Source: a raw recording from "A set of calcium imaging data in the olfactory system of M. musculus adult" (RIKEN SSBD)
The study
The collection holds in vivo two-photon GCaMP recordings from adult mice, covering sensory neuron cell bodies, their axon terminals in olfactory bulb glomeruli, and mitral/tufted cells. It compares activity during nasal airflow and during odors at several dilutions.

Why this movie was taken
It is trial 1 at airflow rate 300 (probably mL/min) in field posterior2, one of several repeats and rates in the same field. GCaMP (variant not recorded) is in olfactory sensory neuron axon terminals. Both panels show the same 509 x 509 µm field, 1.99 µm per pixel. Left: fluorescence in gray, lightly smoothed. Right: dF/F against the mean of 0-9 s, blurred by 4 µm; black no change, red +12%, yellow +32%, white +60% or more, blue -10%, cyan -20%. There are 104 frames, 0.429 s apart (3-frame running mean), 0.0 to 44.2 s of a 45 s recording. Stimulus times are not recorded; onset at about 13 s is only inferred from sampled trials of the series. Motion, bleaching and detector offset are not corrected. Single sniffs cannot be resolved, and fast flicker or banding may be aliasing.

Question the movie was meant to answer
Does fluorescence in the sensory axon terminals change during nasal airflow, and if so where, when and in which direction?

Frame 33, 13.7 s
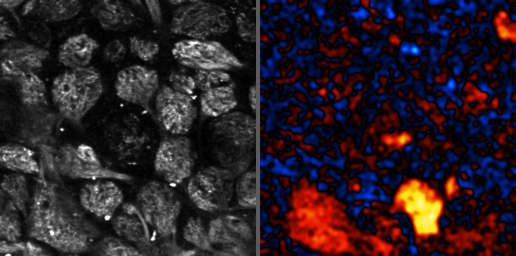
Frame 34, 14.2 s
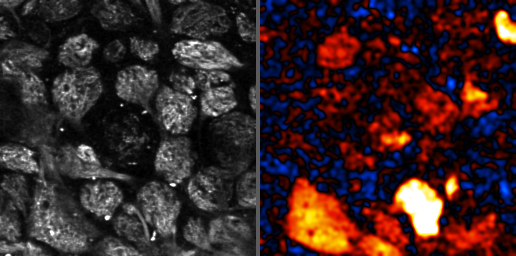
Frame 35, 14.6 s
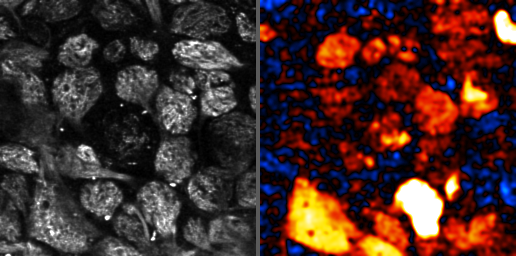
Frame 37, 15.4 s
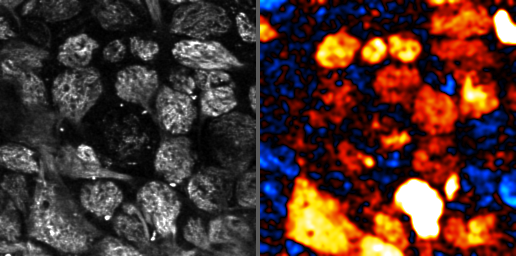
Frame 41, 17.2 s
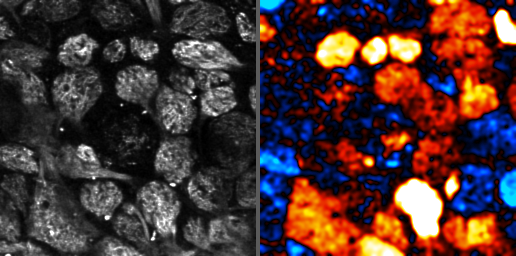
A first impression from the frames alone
One airflow step produces opposite calcium trajectories in different receptor groups. In the frames, the lower-left glomerulus peaks near 15.0 s and decays to a few percent by 23.6 s. The strongest responder peaks at 15.9 s and sinks steadily. Over the same period the row of three starts about 1 s later, climbs to 40-50% and mostly holds. Loss of airflow, bleaching or one indicator time constant cannot make one group fall while another rises. Airflow input to the bulb is therefore carried by phasic and tonic channels, probably set by receptor-specific adaptation, sustained pressure sensitivity or local presynaptic inhibition. A mixed phasic/tonic code for airflow is the most informative feature of the movie.

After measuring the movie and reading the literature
Smell-input clusters answer airflow with different time courses
In one field of a mouse's olfactory bulb, at the fastest airflow tested, some clusters of smell-sensing nerve endings brightened and faded while three others rose later and held in all four trials, but at two slower rates (one trial each) every cluster that brightened faded, so these are not fixed fast and steady channels.

Sensory axons carrying one receptor type gather in one glomerulus, so neighbouring glomeruli report different receptors. The first reader saw some glomeruli fade during airflow while a row of three rose late and held, and proposed phasic and tonic channels.

What cannot be tested comes first. There is no flow, breathing or air-source record, no drug, no second field, and only one trial was opened at each lower rate. Cause is open.

The observation stands. In trial 1 the lower-left glomerulus falls from 58% to 11% by 23.6 s, while the row of three peaks near 18 s and keeps 84-87%. Of 20 hand-placed glomeruli, 7 fall and 3 rise in all four rate-300 trials; the rest are flat, mixed or unscorable. Only two of the three in the row rise every time. Lower-left keeps 18-26 points of signal at 23.6 s in the other trials, and the strongest responder keeps about 65% of its peak, so the contrast is graded.

The channel interpretation is only partly supported. All 3 consistent risers fall at rates 100 and 50, as does every scored response there (12 of 12, 15 of 15). Flow had probably not stopped early, because a suppressed glomerulus stays low and off-responses come near 24-26 s at all rates. Across 311 image blocks, plateau-to-peak is a broad spread, 51 blocks change sign between trials, and 3 of 33 risers still rise at 100. Some order survives at low rates, so glomerulus identity matters as well as rate.

The argument against indicator kinetics was too strong. Filtering the strongest responder fits the four tested late or holding glomeruli at rate 300 (R2 0.88-0.98). The filters transfer poorly to lower rates, but a filter with a power law fits some glomeruli moderately at all three rates and fails for another. Kinetics are weakened, not excluded.

Averaging over three frames blurs onsets by about a second in every glomerulus alike and cannot create opposite slopes lasting 6-8 s. Sampled in-plane drift is within 0.3 pixel; focus was not measured. Slow suppression contributes in some glomeruli, although baseline drift inflates its count in one trial. Adaptation, suppression, mechanical drive and trace odor cannot be separated.

The probable source paper (Iwata 2017, cited) could not be opened; its Figure 1D may plot this. The nearest opened paper, PMC6768483, shows rate-sensitive, glomerulus-specific air responses in the lateral bulb. PMC3027679 found no significant flow-rate effect on slow bulb rhythms without odor, a caution. What may be new is the change of time course with rate, in one field.

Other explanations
1. Slower or nonlinear calcium/indicator kinetics in the risers (about 20% as full explanation; raised after). FOR: low-pass filtering SR fits rate-300 traces (R2 fit: R1 0.96, R2 0.94, R3 0.88, BR 0.98; tau 1.0, 3.9, 5.3, 1.5 s), so glomeruli with different constants could rise while SR falls. A filter plus power law with one shared gain across rates fits R3 moderately (0.83, 0.85, 0.79) and BR (0.90, 0.70, 0.63). AGAINST: the shared-gain model fails for glomerulus R2 at 50 (0.16); with free gain but fixed tau, fits drop at 100 and 50 (R1 0.87, 0.68; R3 0.81, 0.72), and R1's delay shrinks from 0.6-0.8 s to 0.1-0.2 s. Control: synthetic input recovered (tau 1.93 for 2, power 0.5 for 0.5). Weakened, not excluded.
2. Excitation plus slow suppression (about 45% as contributor to LL's fade). FOR: LL dips at 24.9 s and recovers in 4 of 4 rate-300 trials. Suppression is present: 114-159 of 830 bright blocks below -10% at 300, 212 at 100, 136 at 50. AGAINST: before onset the same test gives 1-51 blocks, worst in 300_4, so part is baseline drift; suppression and adaptation are not separable here.
3. Trace odor in the stream (about 35%). FOR: sorption depends on flow rate and odorant; air source unknown. AGAINST: a simple line bolus predicts longer transients at low flow; the opposite is seen.
4. Trial order or state (about 20% for the rate effect). Recording times are unknown; lower-rate fields match less well (image correlation 0.92 at 100, 0.83 at 50; about 2 px shift at 50). The four rate-300 peaks vary without reversing the 10 consistent glomeruli.
5. Motion, focus, bleaching, averaging (under 5%). The field is a single plane and focus was not measured. The 3-frame mean spreads a step over about 1 s, identically in every glomerulus, so it blurs onsets but cannot give opposite slopes over 6-8 s. The 8-bit display and gamma affect amplitude, not sign. Neuropil spill could affect dim R2.

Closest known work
PMC6768483 (passages opened): nearest. Mouse sensory terminals, GCaMP6f; clean-air and vacuum rates change a subset of lateral-bulb glomeruli nonlinearly while dorsal glomeruli are insensitive. Same: glomerulus-specific, rate-dependent response to air. Left as new: the change of time course (rise-and-hold at 300, fade at 100 and 50), not seen in the passages read.
PMC8578712 (passages): odor-evoked glutamate input to mitral/tufted cells shows adapting, facilitating and suppressed patterns; GABA-B block raises presynaptic calcium. Odor, not airflow.
PMC3398873 (abstract and passages): rat, voltage dye, odor; tonic component depends on flow rate, sniff-locked phasic component on inspired volume.
PMC4585128 (passages): prolonged-odor habituation attributed to peripheral adaptation.
PMC3027679 (passages): flow rate reshapes rat bulb output to odor; reports no significant flow-rate effect on slow field-potential activity without odor, which goes against a general mechanical rate effect.
PMC7073388 (passages): not a match.
PMC10904487 (opened): no match for the terms.

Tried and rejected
Fixed indicator filter: fits rate 300, transfers poorly. Shared-gain filter plus power law: partial fits for R3 and BR, fails for R2 at 50, so kinetics are weakened rather than rejected. Two clean classes: no clear gap. Flow ending early at low rates: not supported. Motion and saturation: too small. Superpixels failed on the installed library; 8x8 blocks used. Onset latency too coarse; half-rise used. All 10 searches used; none found a printed account of fading versus holding airflow responses.

